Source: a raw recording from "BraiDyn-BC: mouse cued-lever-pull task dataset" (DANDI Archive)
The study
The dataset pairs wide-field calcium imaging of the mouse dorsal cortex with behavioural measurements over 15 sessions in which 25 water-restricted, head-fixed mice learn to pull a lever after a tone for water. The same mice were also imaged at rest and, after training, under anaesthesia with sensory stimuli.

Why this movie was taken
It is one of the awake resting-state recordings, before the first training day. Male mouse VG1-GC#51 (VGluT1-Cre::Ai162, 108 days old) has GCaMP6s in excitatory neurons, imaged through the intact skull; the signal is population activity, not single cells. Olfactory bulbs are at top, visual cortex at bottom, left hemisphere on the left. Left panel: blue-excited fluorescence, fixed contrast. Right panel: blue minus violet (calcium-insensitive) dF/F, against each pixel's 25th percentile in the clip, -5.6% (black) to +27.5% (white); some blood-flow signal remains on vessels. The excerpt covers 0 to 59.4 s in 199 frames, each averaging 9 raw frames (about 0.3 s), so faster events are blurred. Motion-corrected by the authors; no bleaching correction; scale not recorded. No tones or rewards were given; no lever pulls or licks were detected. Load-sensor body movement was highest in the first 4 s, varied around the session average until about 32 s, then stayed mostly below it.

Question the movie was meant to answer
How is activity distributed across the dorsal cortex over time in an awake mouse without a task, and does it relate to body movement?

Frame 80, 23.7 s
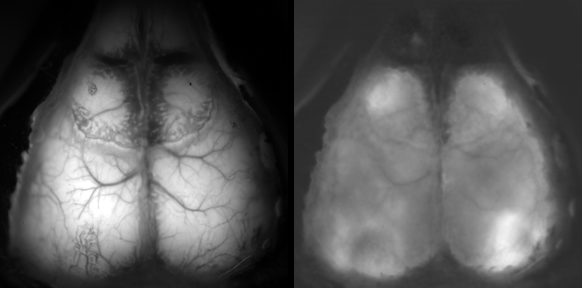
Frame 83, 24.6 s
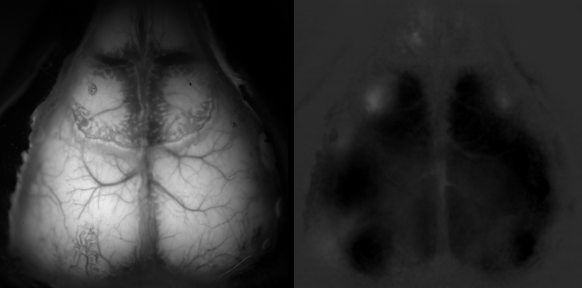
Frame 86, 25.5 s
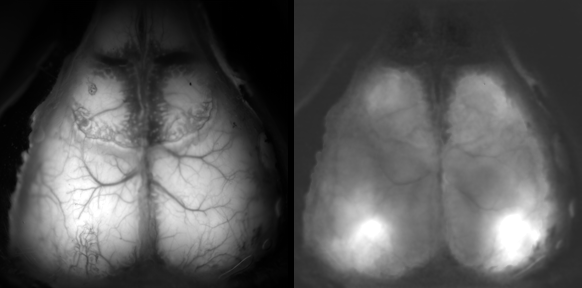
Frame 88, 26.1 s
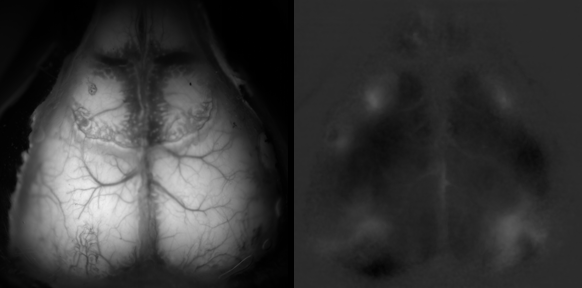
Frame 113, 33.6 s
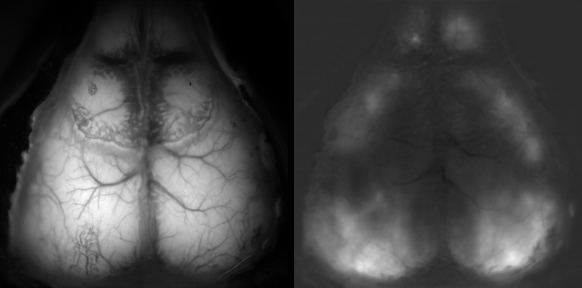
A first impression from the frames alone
Anterolateral and medial-frontal/lateral networks look opponent outside the bursts. Seen: at 21.9, 33.6, 40.5 and 42.3 s the anterolateral strip is active while medial frontal cortex is at or below baseline. At 37.2, 47.4 and 52.5 s medial frontal cortex and the lateral patches are active while the anterolateral strip is below baseline, on both sides. The notes describe each pattern but not this reciprocity. Widespread bursts recruit both. Inference: mutually suppressing orofacial-like and whisker-like networks, perhaps through inhibition or alternating facial behaviours; bursts would override the competition.

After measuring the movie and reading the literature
Two frontal cortex patterns differ but don't oppose
In one minute from a resting mouse, an outer-front strip of cortex and an inner-front-plus-side pattern sometimes light up without each other, but measured over the whole clip, and in five other clips, they do not behave as opposites.

Two tests a claim of mutual suppression needs could not be run: comparison with face and whisker video, and any perturbation. The test that could be run, nonburst correlation without global-signal regression, came out against it: negative in 0 of 6 clips.

The snapshots themselves are mostly real. Of seven named moments, all four with the anterolateral strip active and medial frontal cortex at or below baseline hold; of the three reverse moments one holds fully, one only in the anterior strip, and 47.4 s fails. 

Over time the two patterns do not oppose. Across the main clip they correlate at +0.61. Outside bursts the value is +0.31, but with only 73 slowly varying frames a circular-shift null spans -0.56 to +0.65, so in this clip I can say neither that they are coupled nor that they oppose; independence fits. My earlier statement that opposite-sign moments are a third as common as chance holds only with bursts included; outside bursts they are within chance (27 of 73 frames). In the other five clips the correlation is +0.45 to +0.79 and exceeds the shift null in four. An injected opponent signal of 3% dF/F would have turned the main value negative; 1-2% would not.

Some measurements lean the other way. Regressing the global mean gives -0.41 in frames 74-176, largely from one event at 46-54 s, when medial frontal and lateral regions rose 11-16% and the strip 2.6%. The strip-lateral pair stays at -0.26 without that event, and the anaesthetised clip is also negative after regression. One smoothed strip-lateral value is -0.13. Because the mean contains these regions, regression can create such signs, so they do not establish suppression.

Could processing have produced it? The blue panel shows the same patterns, so not the blood-flow subtraction. 'Below baseline' depends on a per-clip percentile. Averaging to 0.3 s could hide faster alternation, and a 60 s excerpt offers few independent epochs.

What is seen: a separable bilateral anterolateral pattern in 6 of 6 clips. Its cause is untested. The nearest paper opened, PMC11209646, already shows medial frontal and somatosensory areas following pupil while lateral motor cortex does not; the source text read does not address this. Nothing established is new. Conclusion: real dissociated moments, no demonstrated opponency.

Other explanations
1) Mutual suppression outside bursts: predicts negative nonburst correlation; 0 of 6 clips. Weak (1-2% dF/F) or briefly gated suppression is not excluded. About 5%.
2) Alternating facial behaviours driving one pattern at a time, without suppression: untestable here, no face video. Load does not separate the patterns in the main clip (AL-MF difference versus load +0.02, 30 two-second bins); in the other awake clips it is -0.46, -0.49, +0.11, -0.25. It could be the cause of the dissociated epochs within the best explanation; as an account of genuine alternation, about 10%.
3) Processing artefact: the blue panel agrees (r 0.96-0.98), so blood-flow subtraction did not create the patterns. Baseline choice does change which frames count as 'below baseline'. About 5%.
4) Global-mean regression: yields negative values in the main and anaesthetised clips where raw ones are positive; it explains how opponency could seem confirmed, not the frames themselves.

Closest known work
Nearest, PMC11209646 (opened by keyword): wide-field voltage at rest; medial frontal and medial/secondary somatosensory activity correlates with pupil (up to 0.6), lateral motor slightly negative and not different from shuffled. Same: lateral-motor versus medial-frontal/somatosensory split. Differs: correlation with pupil, not between areas. 
PMC8285666 (opened by keyword): whisker stimulus in trained mice transiently lowers tongue/jaw cortex while whisker areas are excited. Differs: evoked, learned. 
PMC5648115 (opened by keyword): calcium connectivity with global signal regressed; anti-correlation is anterior-posterior, mainly under anaesthesia. 
PMC11116703 (opened by keyword): group ICA separates cortical components; lower correlation between them awake. 
PMC7332290 (opened by keyword): ALM activity accompanies licking together with whole-face and body movement. 
PMC6608481: tried, not available. 
Left as new: nothing established; only an unreplicated 7 s dissociation.

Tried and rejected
Cross-hemisphere pairs: all frames +0.54, +0.64; nonburst +0.20 for left AL-right MF. Lags: largest r at or within 0.3 s of zero; minima -0.30 main (0.9 s), -0.41 in rec_16130903 (2.1 s), read as flanks of the rhythm, not tested further. Partial on hindlimb, retrosplenial, visual regions: nonburst AL-MF +0.32 to +0.52. NMF outside bursts: AL component versus MF/LAT component -0.04, versus lateral component -0.20 (main); -0.66 against an olfactory/lateral component in rec_16130903; de-mixed factors, so not counted as raw opposition, but they lean against my reading. AL-LAT partial is also slightly negative in some low-activity subsets of rec_16130973 (-0.17) and 0909 (-0.06). AL-VIS nonburst -0.08, -0.16, -0.20 in three clips, a different pair. Regions in other mice were placed by brain outline: approximate. Not possible here: face video, full-rate frames, the rest of the 10 min recording, all 25 mice.

